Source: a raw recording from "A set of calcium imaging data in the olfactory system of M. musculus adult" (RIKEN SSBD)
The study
The authors use in vivo two-photon GCaMP imaging in adult mice to record olfactory sensory neuron (OSN) cell bodies, OSN axon terminals in olfactory bulb glomeruli, and mitral/tufted cells. They compare activity during nasal airflow and during odors at several dilutions.

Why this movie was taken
It is one of a series of repeated trials at airflow rates including 100, 200 and 300 (probably mL/min). This is rate 100, field posterior3, trial 1, and was not chosen for what it shows. It images OSN axon terminals in glomeruli; the GCaMP variant is not recorded. Both panels show the same 509 x 509 µm field (1.99 µm per pixel). Left: fluorescence in gray, lightly smoothed. Right: dF/F against the mean of 0-9 s, 4 µm blur: black no change, red +12%, yellow +32%, white +60% or more, blue -10%, cyan -20%. 104 frames, 0.429 s apart (3-frame running mean), 0.0 to 44.2 s. Stimulus times are not recorded; onset near 13 s is only inferred from sampled trials of the series, and the end is unknown. No motion or bleaching correction; single sniffs cannot be resolved and fast flicker or banding may be aliasing.

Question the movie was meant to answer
Does fluorescence in the OSN terminals change during nasal airflow at this rate, and if so where and when?

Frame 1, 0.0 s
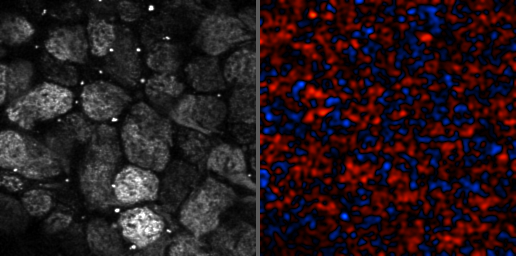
The olfactory sensory neuron (OSN) axons end here in some thirty glomeruli on the bulb surface, rounded or elongated knots of neuropil mostly 60-120 µm across. From other work, the OSNs feeding one glomerulus generally express the same odorant receptor, so each glomerulus acts as one input channel. Spikes arriving from the nose open presynaptic calcium channels, and the calcium that enters drives glutamate release onto mitral, tufted and periglomerular cells while brightening GCaMP. The dark seams between glomeruli probably hold unlabelled periglomerular cells, glia and vessels.

The experiment asks whether airflow alone drives these terminals. Many OSNs are known to respond to mechanical force as well as odor, through the same cAMP cascade, though trace odorants in the air could also contribute.

The terminals are at rest now, well before the inferred onset. Glomeruli differ severalfold in GCaMP brightness, which could reflect indicator expression, axon density, depth or resting calcium, so a bright glomerulus is not necessarily an active one. Relative to baseline, fluorescence varies only in small patches of either sign, finer than a glomerulus and ignoring its borders. That fits detection noise: no glomerulus is responding as a unit, though weak spontaneous or sniff-locked activity could be hidden beneath it.

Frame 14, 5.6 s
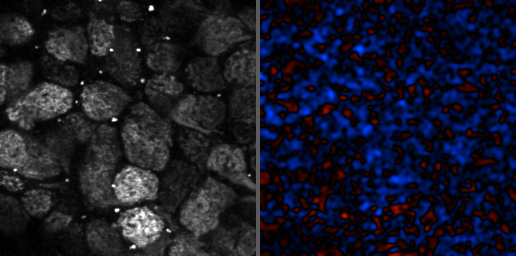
The terminals are still at rest, and no glomerulus has gained or lost calcium as a unit. Brightness ranking and glomerular outlines are unchanged.

What did shift is a weak, shared drift. Fluorescence sat slightly above the baseline mean for the first 3 s or so, then by 4.7-5.6 s dipped a few percent below it over much of the field, least in the lowest part. The dip runs across neighbouring glomeruli and the seams between them. Separate receptor channels would not be expected to change so evenly, so a slight focus shift with breathing or brain movement, or bleaching, is the likelier cause. A small fall in sniff-driven input common to many OSNs is possible, but these frames cannot separate it from those causes.

A brighter patch at 3.9 s, straddling a glomerular border, was gone by 4.7 s and does not count as a response. Drift of this size sets the floor: an airflow response should exceed it and follow glomerular boundaries.

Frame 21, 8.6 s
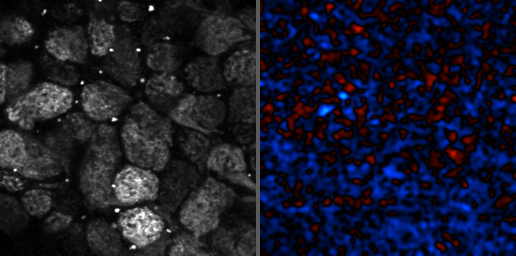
The terminals remain at rest: no glomerulus gains or loses calcium as a unit, and their relative brightness is unchanged.

The shared dip did not last. Fluorescence climbed back to about baseline by 6.4-6.9 s, slightly above it in places, then fell a few percent again by 8.2-8.6 s, now most clearly in the lower part that the first dip had largely spared. Bleaching does not reverse, so it cannot by itself explain the earlier dip. Slow tissue or focus movement fits better, or breathing and heartbeat aliased by the 0.43 s sampling. A real, sniff-linked rise and fall in common OSN input is still possible, but it should follow glomeruli rather than cross the seams.

From 7.7 s, small paired gains and losses flank the seam between the bright elongated glomerulus and the round one beside it. They cover only parts of their edges, so a slight local displacement is likelier than terminals firing.

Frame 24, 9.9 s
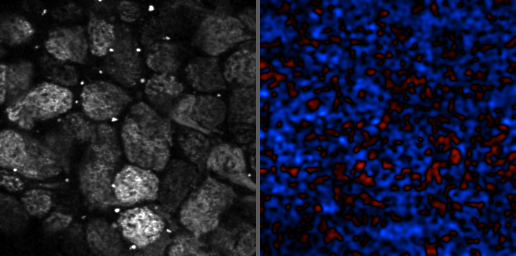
The terminals are still at rest: no glomerulus gains or loses calcium as a unit, and the gray-level ranking of glomeruli holds.

The slight dip has spread. At 8.6-9.0 s it was clearest in the lower part; by 9.9 s the upper and middle field have joined it, so most of the field now sits about 2% below baseline, and individual glomeruli 2-4% below. The lower part has eased only a little. The dip still crosses glomeruli and seams alike. A loss that spreads this way, regardless of receptor channel, favours slow tissue or focus movement over a change in OSN firing. The paired gains and losses at the seam between the elongated and round glomeruli have largely faded, as a small, reversible displacement would predict.

Weak gains persist around a dim glomerulus right of centre and its borders. They are patchy and do not fill it, so movement at its edges is likelier than presynaptic calcium entry, though a faint spontaneous input cannot be excluded.

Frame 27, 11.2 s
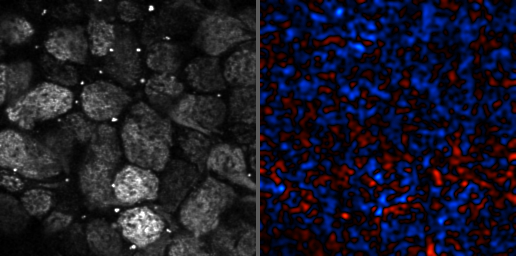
The OSN terminals still show no glomerulus-specific calcium response. Instead, the shared dip is reversing. Fluorescence stays mostly below baseline at 10.3 s, begins to recover through the lower-middle field by 10.7 s, and by 11.2 s is back near baseline there, with small patches above it, while much of the upper field remains 1-2% low. The recovery runs through bright and dim glomeruli and the seams between them, as the earlier swings did, so slow tissue or focus movement remains likelier than firing in many separate receptor channels.

The seam between the two brightest glomeruli, which lie side by side below centre, supports this: by 11.2 s there is a weak loss along one facing edge and a gain along the other, while neither glomerulus brightens as a whole. A small displacement would do that; presynaptic calcium entry should fill the terminals' neuropil.

The rise precedes the inferred airflow onset, but that time is uncertain, so a faint, widespread early input cannot be ruled out.

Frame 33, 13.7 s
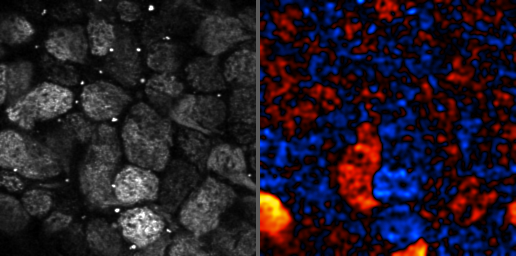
The OSN terminals are now responding, and the signal meets the earlier test: it exceeds the drift and follows glomerular borders. A resting-dim glomerulus at the lower left edge brightens first, by about 10% at 13.3 s and 20-30% at 13.7 s. By then a long glomerulus beside the two bright neighbours has filled to its outline, at about 8-10%, and two cut off by the bottom and right edges have risen by roughly 15%. A large lower-right glomerulus gains only weakly.

Presynaptic calcium entry driven by OSN spikes is the likely cause. The timing fits the inferred airflow onset, but mechanical force and trace odorants remain inseparable. Selectivity suggests that receptor channels differ in sensitivity. The lower-left glomerulus also leads in repeat trials, so its lead is probably real; frame averaging and line-by-line scanning still limit the order among the others.

The two bright neighbours instead fall by several percent, across most of each. Reduced tonic firing or presynaptic inhibition by periglomerular cells could do this, but so could a focus shift.

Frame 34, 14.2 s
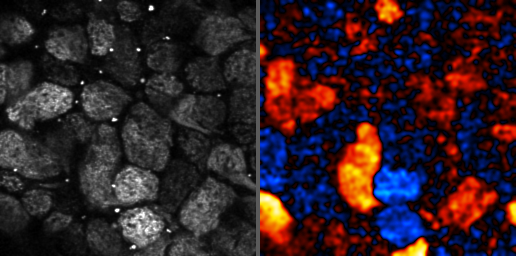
The airflow-associated response is deepening and recruiting more receptor channels. Terminals in the long glomerulus more than double their gain, from 8-10% to about 20%; the bottom-edge and right-edge glomeruli double to about 30%, and the lower-left glomerulus climbs to about 30%. The large lower-right one now fills its outline at about 12%. Patchy gains along the left side at 13.7 s have resolved into a dim edge glomerulus and part of its bright elongated neighbour, and one at the top edge has joined. OSN spikes probably keep arriving faster than terminals clear calcium, while slower or less sensitive inputs add in; indicator kinetics and the running mean also stretch the rise.

The two bright neighbours fall to about -10%, now nearly filling their outlines, while the large central glomerulus above them barely changes. That selectivity weakens the focus-shift explanation. Reduced tonic OSN input fits better. So could presynaptic inhibition, which other work links to GABA-B and D2 receptors on these terminals [PMC7304284, PMC8059884], but calcium imaging alone cannot separate them.

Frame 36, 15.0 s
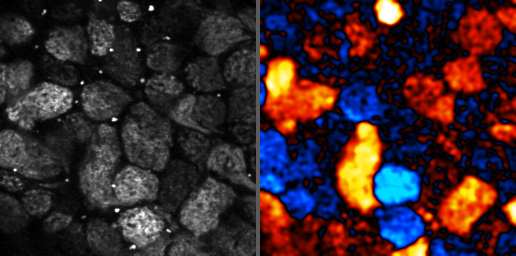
The OSN inputs now diverge in time as well as sign. Terminals in the lower-left glomerulus, the first to respond, already fall from about 30% to 12-15%, and the bottom-edge one turns down after peaking above 40% at 14.6 s. The top-edge one climbs from about 20% to nearly 60%, the right-edge one to 45% and the dim left-edge one to nearly 40%. The long glomerulus levels off near 30-35%, the lower-right one reaches about 20%, and weaker gains of roughly 10% fill several upper-right glomeruli and an upper-middle one. One shared movement would hardly produce such different time courses. Receptor channels probably differ in sensitivity, arrival of the stimulus and adaptation; presynaptic inhibition or a changing sniff could also cause early declines.

Suppression is spreading too. The upper of the two bright neighbours nears -20%, the lower -10%, and the round glomerulus above the long one and a small lower-left one now fall as units. GCaMP can dim only if these terminals held calcium at rest, so tonic input is probably being reduced. Clearing of background odorants is one possible reason, though clean air barely changed resting glomerular activity in awake mice [PMC13116878]; presynaptic inhibition remains possible.

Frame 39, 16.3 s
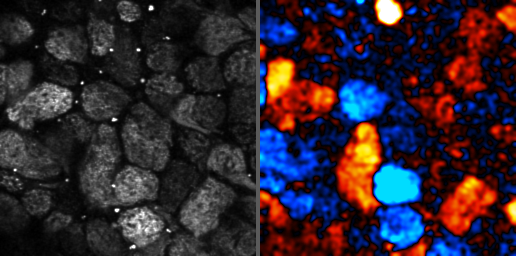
Excitation is now waning in most recruited OSN channels while suppression deepens. Terminals in the bottom-edge glomerulus lose most of their gain within 1.3 s, from 35% to about 10%, and the long one falls from 30-35% to roughly 20-25%. The lower-right and elongated left-side glomeruli also decline, and the weak upper-right gains are fading. An upper-middle glomerulus that rose about 10% is already back at baseline. The top-edge glomerulus instead climbs further, to roughly 70%, and the dim left-edge and right-edge ones lose little.

Meanwhile, the round glomerulus above the long one deepens from about -5% to nearly -15%, the lower bright neighbour dims slightly further, and an upper-left glomerulus now falls as a unit. The upper bright neighbour passes the -20% display limit, to about -23%.

If the stimulus had simply ended, gains and losses should both relax toward baseline. Instead, excited OSNs are probably adapting at very different rates while tonic input elsewhere stays reduced, with slow calcium clearance prolonging the falls. Lasting presynaptic inhibition could contribute to both. A shared downward drift may add a few percent, but the unequal changes make it an incomplete explanation.

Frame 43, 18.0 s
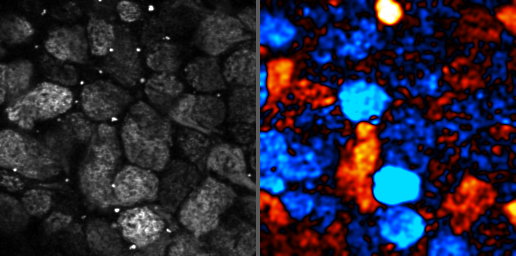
The OSN inputs keep diverging: the excited channels lose calcium while tonic input to others apparently keeps being withdrawn. Terminals in the round glomerulus above the long one deepen from about -15% to nearly -20%, the lower bright neighbour reaches about -15%, and the upper one falls beyond the display limit to nearly -30%.

Over the same interval the bottom-edge glomerulus returns fully to baseline, the dim left-edge one drops from about 30% to under 20%, and the long, elongated and lower-right ones fade more gently. The top-edge glomerulus eases only to about 60%, so a uniform loss of input is unlikely. Two channels change sign: an upper-middle glomerulus and one right of the midline, both about 10% up at 15.0 s, now sit 6-8% below baseline. A brief excitation followed by suppression suggests that two processes act on the same terminals.

GCaMP usually decays faster than this suppression grows, so its slow build-up suggests gradually falling input or mounting presynaptic inhibition. The large central glomerulus slips to about -5%, more than the seams and most quiet glomeruli, so part of that loss is probably its own and part shared drift.

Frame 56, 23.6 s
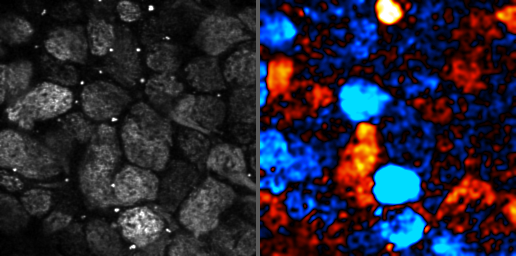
The OSN inputs have settled into a near-steady pattern, so the divergence described at 18.0 s has largely stopped. Terminals in the long glomerulus stay near 15-17% overall and just above 20% in their upper part, the lower-right and dim left-edge ones fluctuate without a clear trend, and the round glomerulus levels off near -20%. The channels beyond the display limits are steady too, judging from raw fluorescence: the top-edge glomerulus stays near 55-60% and the upper bright one near -30%.

GCaMP signals usually decay within a second or two, so gains held for over 5 s imply continuing OSN spikes, and airflow is probably still on. Adaptation therefore looks partial in these channels, including the first responder at the lower left, which holds near 6-8%. The bottom-edge glomerulus is the exception: it stays at or slightly below baseline, so its adaptation looks complete. Sustained losses fit a lasting reduction in tonic input or maintained presynaptic inhibition.

The large central glomerulus wavers between -2% and -4% without recovering fully. That loss fills its outline while the seams stay at baseline, so mild suppression is likelier than drift alone. By 23.6 s, paired gains and losses edge the lower bright and lower-right glomeruli, probably a small displacement.

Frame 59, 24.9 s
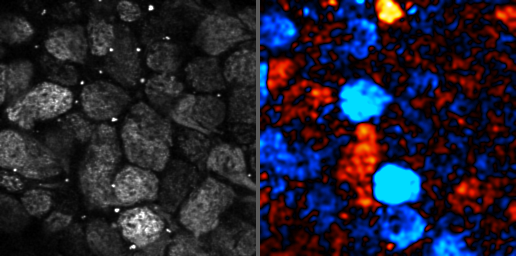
The airflow response is beginning to unwind: excited OSN terminals lose calcium while suppressed ones regain it. From about 24.0-24.5 s the right-edge and dim left-edge glomeruli halve, from about 20% to 9%, the top-edge one drops below the 60% ceiling to about 40%, and the long one slips from about 16% to 10%. The lower-right glomerulus shrinks to a patchy remnant, and the first responder falls nearly to baseline.

Meanwhile, the lower bright, upper-left and large left-side glomeruli each recover by several percent, and two small lower-left ones lose most of their deficit. A shared drift would not move both groups toward zero. As set out at 16.3 s, that convergence is what a weakening or ended stimulus should produce. The same turn comes near 24 s in repeat trials, so airflow has probably been shut off about 10 s after it began; a chance change in sniffing is unlikely to recur at that time.

Recovery is uneven. The upper bright glomerulus is already rising beneath the display limit, from about -30% to -25%, while the round one barely moves from -20%. Tonic input may return there later, or presynaptic inhibition may outlast the stimulus.

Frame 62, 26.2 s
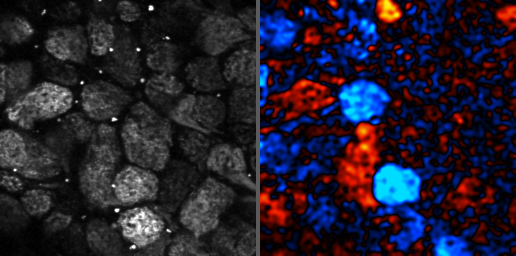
The suppressed OSN channels lead the return toward baseline, now including the round glomerulus that lagged at 24.9 s. Its terminals rise from about -20% to -15%, first in the lower part, and the upper bright one continues from about -25% to -19%, showing its first spots above the display limit. The lower bright and large left-side glomeruli regain a few more percent, and two small lower-left ones reach or slightly pass baseline. Tonic firing is probably resuming at different rates, or presynaptic inhibition is lifting.

Excitation unwinds less uniformly. The dim left-edge glomerulus fades to baseline, the right-edge one nearly so, and the top-edge one slips to about 25%, but the long one holds near 10%. Calcium clearance alone should have lowered it further, so some OSN spiking probably continues, as afterdischarge or because airflow has weakened rather than stopped.

The first responder, nearly silent at 24.9 s, regains about 6% across its outline, while the bright elongated glomerulus stays near 6%. Renewed firing after adaptation is plausible in the first responder, because no matching rise occurs in quiet glomeruli.

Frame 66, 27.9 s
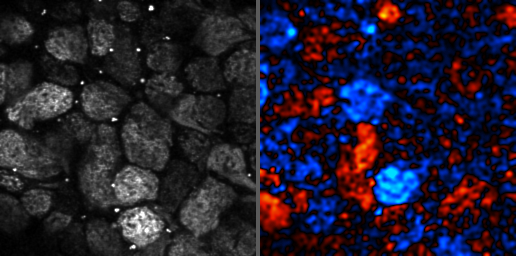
The suppressed OSN channels keep regaining calcium, so tonic input is probably returning or presynaptic inhibition is lifting. Terminals in the upper bright glomerulus rise from about -20% to roughly -15%, unevenly. The round one climbs from about -15% to -10%, the lower bright one nears baseline, and one at the bottom edge loses about half its deficit. Two small lower-left glomeruli go further: suppressed by 7-11% before the turn, they now sit about 5% above baseline, perhaps a rebound in OSN firing. GCaMP reports calcium rises quickly, so these seconds-long returns probably reflect gradual recovery of input rather than indicator lag.

Excitation still unwinds patchily. The top-edge glomerulus slips to about 14% and the bright elongated one fades slightly. The long glomerulus keeps about 12% along its upper part while its lower and left parts fade to about 6%. One receptor channel should fall more evenly, so it may comprise two adjoining glomeruli.

The first responder climbs to about 10%, and weak gains refill part of the lower-right one. Residual or renewed firing is possible, but drift could produce the latter.

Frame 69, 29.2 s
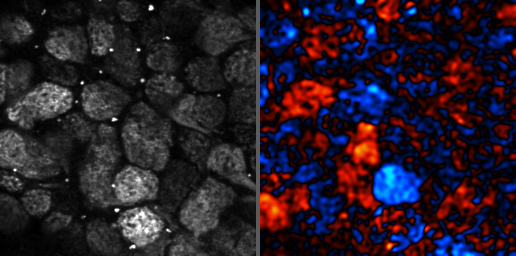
The OSN channels no longer move together toward rest: suppression keeps lifting, but some excited terminals gain calcium again. Those of the bright elongated glomerulus, patchy at 27.9 s, fill its outline at about 9% by 28.8 s and hold. The fading noted at 27.9 s was therefore temporary. The first responder also persists, at about 11%, and the two small lower-left glomeruli stay about 5% above baseline, while the top-edge glomerulus falls from about 14% to 8%. Renewed or lingering spiking in particular receptor channels is probable, perhaps with resumed sniffing or residual odorants.

The round glomerulus thins from about -10% to a patchy -6%, and the upper bright one rises slightly but stays below -10%. Tonic input is probably returning to them at different rates. The wider field also creeps upward by less than 1%, so shared drift adds little to these changes and cannot explain the top-edge fall.

The upper long glomerulus sharpens into two brighter spots within an average gain near 13%. This keeps adjoining glomeruli plausible.

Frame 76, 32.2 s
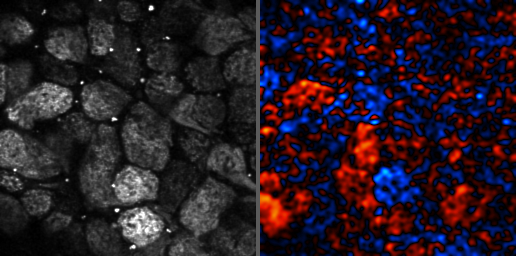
The OSN terminals keep losing their suppression, while a subset of channels stays mildly excited. The upper bright glomerulus recovers from roughly -13% to a patchy -6%, mostly by 30.9 s and more slowly after; the round one thins to about -3%, and the weak deficit at the bottom edge nearly clears. Tonic input is probably nearly restored, with the upper bright channel slowest. The two small lower-left glomeruli, suppressed earlier, stay 5-7% above baseline, so their return overshoots rather than merely restoring input.

The strongest responder, at the top edge, sinks to about 5%, yet the first responder holds near 12% and the lower-right glomerulus keeps a broad but incomplete gain of about 5%. Both had faded early, so renewed firing after adaptation is plausible, perhaps as sniffing resumes. The surrounding field shows no matching rise, which weakens shared drift.

In the long glomerulus, the two spots merge into a more continuous gain of about 9% by 30.9 s, then weaken. This makes my suggestion of two adjoining glomeruli less convincing. The elongated one holds near 8-9%.

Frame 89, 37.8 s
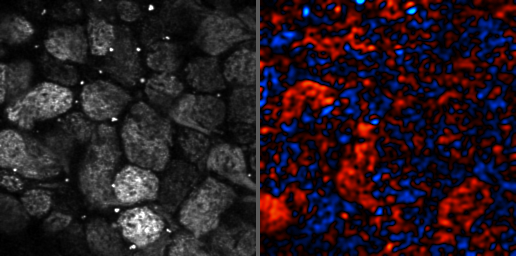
The last strongly suppressed OSN channel is now nearly back to its resting calcium, while weak excitation persists in four others. Terminals in the upper bright glomerulus stay roughly 5% below baseline to 36.5 s, increasingly patchily, and by 37.8 s only remnants remain. Tonic input has probably returned, or presynaptic inhibition has lifted. At 35.2 s, a thin gain and loss line the seam with its lower neighbour and soon fade, so slight displacement may make this recovery look less smooth.

The first responder eases from about 12% to 9%, and the elongated glomerulus stays near 8%. The lower-right one, incomplete at 32.2 s, fills its outline at about 7-8% around 35 s, then eases to about 5%. GCaMP clearance cannot explain gains lasting this long, and a sideways shift of well under a micrometre does not account for averages across whole outlines, so continued or renewed spiking is likelier, perhaps from sniffing or residual odorants.

The long glomerulus evens out to about 6% along its length, further weakening my two-glomerulus suggestion.

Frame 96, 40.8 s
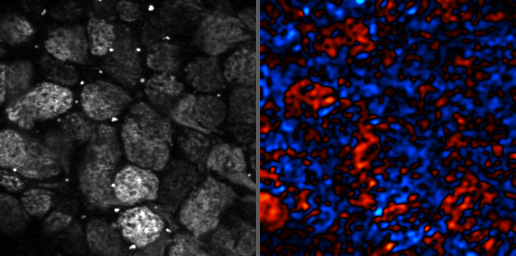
The weak late excitation is now fading in part, but a shared downward drift makes it look faster than it probably is. From 39.5 s, and most clearly by 40.8 s, much of the field slips about 1-2% below baseline, across glomeruli and seams alike. As before the stimulus, that favours slow tissue or focus movement over reduced firing in many receptor channels. It also hides whether the upper bright glomerulus has fully regained its tonic input.

Terminals in the long glomerulus lose about as much as their surroundings: a gain near 6% across most of the outline narrows to a strip beside the large central glomerulus, about 4% on average. Residual OSN spiking may be dwindling there, but drift could account for much of the fall.

The elongated glomerulus rises slightly to nearly 10% at 38.6 s, then shrinks to about 5%, and the lower-right one turns patchy. The first responder still holds near 8% despite the drift, making continued spiking most convincing there.

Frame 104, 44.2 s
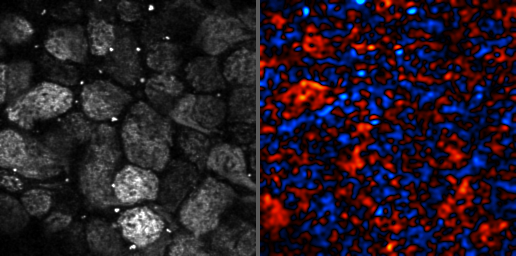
The OSN terminals end the recording close to rest, with weak excitation left in a few channels. The shared dip eases from about 42 s and most of the field returns near baseline by 43.8-44.2 s, supporting movement as its cause. With that mask lifted, the upper bright glomerulus shows no coherent deficit, so its tonic input has probably returned, or presynaptic inhibition has lifted.

The first responder slips only slightly, to about 6-7%, and the elongated glomerulus regains about 7-9%. Gains strongest along its upper edge, with a thin loss beyond its lower edge, suggest that displacement shapes the pattern, although most of its outline is raised. The lower-right glomerulus briefly fills better around 42.5-42.9 s, then turns patchy again, while the long one keeps only an uneven strip.

At this rate, then, probable airflow produced channel-specific gains and losses of presynaptic calcium, some lasting and some brief, that mostly reversed. Whether mechanical force, trace odorants or inhibition drove them stays unresolved.

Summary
OSNs expressing the same receptor generally converge on one glomerulus, so each glomerulus reports one input channel. Spikes from the nose admit presynaptic calcium, which drives transmitter release and brightens GCaMP. Until about 12 s the terminals were at rest, with only shared drift of a few percent.

From 13.3-13.7 s the channels diverged. The lower-left glomerulus led, peaking near 30% at 14.2 s. The bottom-edge one passed 40% at 14.6 s but was back at baseline by 18 s, while the long, right-edge, dim left-edge and top-edge glomeruli kept part of their gains, the top-edge one at 55-70%. The two bright neighbours fell from 13.7 s and the round glomerulus from 15.0 s; losses reached about 30% in the upper bright one and 20% in the round one. Two glomeruli rose about 10%, then dropped below baseline. This pattern held to about 23.6 s, implying continuing spikes in some channels and, probably, reduced tonic input or presynaptic inhibition in others.

Both groups turned back toward baseline from about 24 s, at unequal rates; the upper bright glomerulus needed until about 38 s. Two small suppressed glomeruli overshot by 5-7%, and the first responder regained about 12%. Weak excitation below 10% remained in a few channels at 44.2 s.

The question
The movie answers this largely. Fluorescence clearly changes: by 13.7 s, gains and losses exceed the earlier drift and follow glomerular outlines, and at 18.0 s the upper bright glomerulus is visibly dimmer even in the gray image. Opposite signs in neighbouring glomeruli argue against one shared movement. The changes occupy a subset of glomeruli across the field, start near 13.3 s, turn near 24 s and mostly reverse by 44.2 s.

Two repeat trials at this rate show the same glomeruli changing in the same direction, with the same onset and the same turn near 24 s, so a stimulus of about 10 s is likely. In one trial at rate 200 and two at 300, the lower-right glomerulus gains more (near the 60% ceiling), and the first responder rises briefly and then falls to about -20%, so the response depends on rate. Attribution to airflow itself is less secure: stimulus times are not recorded and there is no no-flow control. Mechanical force, trace odorants and inhibition cannot be separated. Gains of about 5% late in the movie overlap with drift.

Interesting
1. Suppression of resting calcium. The two brightest glomeruli at rest dim, perhaps because tonically active channels lose input or receive presynaptic inhibition. Other work finds that glomeruli in awake mice carry resting activity sustained partly by OSN spiking and nasal airflow, and that clean air barely changes it [PMC13116878], which makes clearing of background odorants a weaker explanation. I am confident of the dimming, which repeats, but not of its cause; the bright elongated glomerulus is excited, so brightness does not predict sign. Test: block GABA-B and D2 receptors, use odor-free air, and occlude the naris to measure tonic calcium.

2. Different adaptation, with late regain. The bottom-edge glomerulus adapts fully within about 4 s, while the long one keeps about half its peak. The first responder falls early, reaches baseline at the turn, then regains about 12%; that dip and regain recur in both repeats, and sideways movement does not account for it. Receptor-channel adaptation followed by renewed firing is possible, and the reversal at higher rates suggests that excitation and suppression compete in this channel. I am confident of the early difference and fairly confident of the regain. Test: step the flow rate finely with recorded flow and respiration.

3. Slow, unequal recovery from suppression. The upper bright glomerulus recovers over more than 10 s, longer than GCaMP usually takes to respond, suggesting gradual return of input, whereas two small glomeruli return within 2-3 s and overshoot. I am confident of the slowness, which repeats. Test: vary airflow duration and image OSN cell bodies, where bulbar presynaptic inhibition should not act.

